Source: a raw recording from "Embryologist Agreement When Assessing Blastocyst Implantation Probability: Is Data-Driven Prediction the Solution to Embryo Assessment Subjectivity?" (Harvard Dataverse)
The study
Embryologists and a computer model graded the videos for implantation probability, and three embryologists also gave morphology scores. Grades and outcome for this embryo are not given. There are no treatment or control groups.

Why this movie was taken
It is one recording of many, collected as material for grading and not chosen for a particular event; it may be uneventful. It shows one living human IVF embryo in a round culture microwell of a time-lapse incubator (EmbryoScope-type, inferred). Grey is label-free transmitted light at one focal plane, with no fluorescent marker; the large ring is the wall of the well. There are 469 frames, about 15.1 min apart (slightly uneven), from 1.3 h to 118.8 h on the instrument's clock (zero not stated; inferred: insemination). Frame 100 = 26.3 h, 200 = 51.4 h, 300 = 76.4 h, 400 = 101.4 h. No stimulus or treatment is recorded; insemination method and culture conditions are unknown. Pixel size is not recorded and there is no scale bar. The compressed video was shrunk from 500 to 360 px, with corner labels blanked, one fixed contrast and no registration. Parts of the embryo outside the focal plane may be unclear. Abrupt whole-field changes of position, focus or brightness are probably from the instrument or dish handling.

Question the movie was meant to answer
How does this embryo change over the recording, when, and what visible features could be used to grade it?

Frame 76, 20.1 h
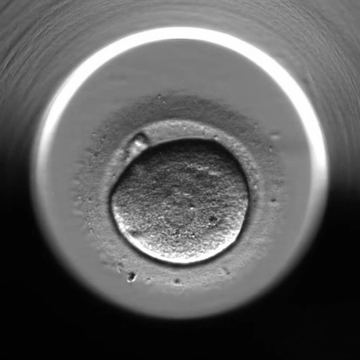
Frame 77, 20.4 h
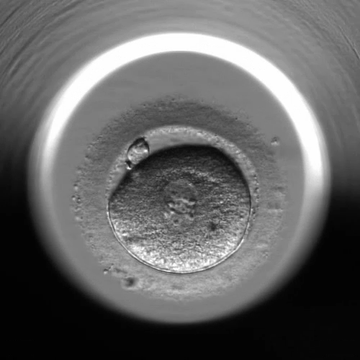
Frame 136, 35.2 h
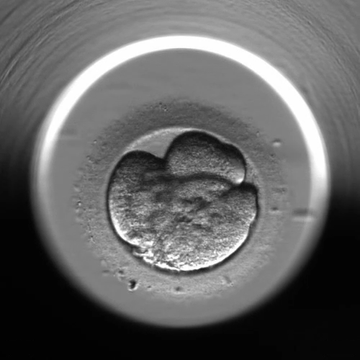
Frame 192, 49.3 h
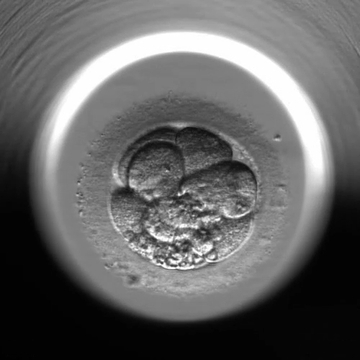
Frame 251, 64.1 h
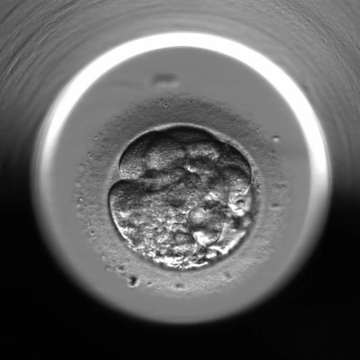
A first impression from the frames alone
The fragment mass grows during a non-dividing three-cell interphase, possibly from a fourth blastomere breaking up. Seen: at 38.2 h a smooth, pale body lies low beside three large cells and few granules are visible. By 44.7 h granular fragments fill this region, although the three cells have kept their places and none has visibly divided. The notes record that the smooth body is lost after about 42 h. Known: fragmentation is usually tied to the cleavage divisions. Inference: the smooth body may have been a hidden fourth cell, or a large anucleate piece, that fragmented in place. This would explain both the apparent three-cell stage and the later excluded debris. A change of focus between 41.5 and 44.7 h weakens the comparison.

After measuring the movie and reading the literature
A focus shift mimics a cell breaking up
In one early human embryo, a smooth body seems to turn into granular fragments between cell divisions, but the switch coincides with a shift in the camera's focus, and fragments had been there since the first division more than ten hours earlier.

The decisive test, other focal planes at 43-45 h, cannot be run on this one-plane file, and one available test, recovery at a brief partial refocus (frames 183-187), came out against focus as the whole story.

The first reader saw a smooth body at 38 h replaced by granules at 44.7 h and suggested that a hidden fourth cell fell apart between divisions. Both appearances are real in this one embryo, but they were seen at different focus.

Fragments did not arise in this interval. Granules appear as the first cleavage furrow closes, at about 26 h, and stay. At second cleavage, about 36 h, the lower body is crumpled and granular with bright granules above it; its outline then smooths.

The body keeps its place and smooth rim until frame 169, about 43.6 h, then turns granular over about five frames. In those frames the well wall thickens from 12-13 to 18 px and a fixed zona speck loses a third of its contrast. Neither is part of the living cells, so the focal plane moved. A fine-to-coarse texture ratio at the site rises from 0.71 to 1.09 and returns to 0.61 once focus is back. In a second excursion, at about 69-73 h, it goes from 0.60 to 1.00 and back to 0.58. Thus the change occurs and reverses in 2 of 2 excursions, r = 0.62 and 0.88. The ratio was chosen after a simpler measure failed in the second.

Against this, the ratio stayed at 0.92-0.98 at 184-187 although focus was partly back, and no clear lens shows. Cells were dividing then. A focused frame, 136, was also fine-textured, and left-edge bubbles change before the focus step. Some real fragment movement is therefore possible. A smooth-bounded body is at the site again at 197-224, but I cannot prove it is the same one.

A lost fourth blastomere is unlikely. The body is a thin wedge with no nucleus seen, both earlier cells seem to furrow, and at least six, probably seven or more, outlines follow; six alone would fit three cells.

In 0 of 3 other embryos did I find a clear equivalent. The record does not mention the event; the source paper was not found. The nearest opened review, PMC11092204, already describes dynamic fragments and fragmentation at interphase, so nothing biological is left as new. Single-plane recording could itself have produced the finding, and at about 80% I think it mostly did. Claim limited to this embryo.

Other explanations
1. Fourth blastomere breaks up in place (first reader): about 4%. FOR: only three large cells are obvious at 38-45 h. AGAINST: the body is a thin wedge, about 65 x 25 px in an embryo roughly 150 px wide, no nucleus seen; furrows at frames 136-140 suggest both 2-cell blastomeres divided; at least six, probably seven or more, outlines by frames 193-199, where three cells give at most six. The count is by eye in one plane; six alone would fit three cells.
2. Large anucleate piece truly splits, coinciding with the focus step: about 8%. FOR: no clear lens or smooth texture at 184-187. AGAINST: timing; texture reversed by 199; second excursion.
3. Fragments shift or rotate and replace the smooth body in view: about 8% as the main cause; it may also accompany the focus effect. FOR: left-edge bubbles change from frame 164. AGAINST: lower body kept its place at 150-169.
4. Drift or splice: under 1%; well shift under 1 px at the switch, which runs over about 5 frames.
Figures are judgements, not computed.

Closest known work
Nearest opened: PMC11092204 (passages), a review of cytoplasmic fragmentation. Same: fragments are dynamic, can be reintroduced, disappear or move round a blastomere; it cites Chavez et al. linking mitotic errors to fragmentation 'at interphase or after first cytokinesis'. Differs: no focus-driven case like this. Left as new: nothing biological; only a caution for one-plane reading in one embryo.
PMC8836137 (passages): fragment types, size cut-offs, extrusion and reabsorption, exclusion at compaction. Differs: no fourth blastomere breaking up in a three-cell interval in the passages read.
PMC10875028 (passages): fragments pinch off blastomeres after micronucleation and may carry chromosomes. Differs: our movie has no DNA marker.
PMC5081708 (passages): order and timing of human cleavages; excessively fragmented embryos excluded. Differs: not about fragment dynamics.
PMC11955249 (not opened; abstract opening seen): cleavage-stage segmentation.

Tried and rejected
Band-pass contrast alone as a fragment measure: it mixes rim, focus and granules. First debris-speck window missed the speck after frame 140 and was replaced. Absolute fine texture as a focus-linked measure: r = 0.67 in the first excursion but 0.11 in the second; only the fine/coarse ratio agreed in both, so the ratio is partly chosen after the fact. Recovery of the lens at 184-187: came out against focus alone. Blastomere count by eye: indicative only. Wall index in the other movies: not usable.

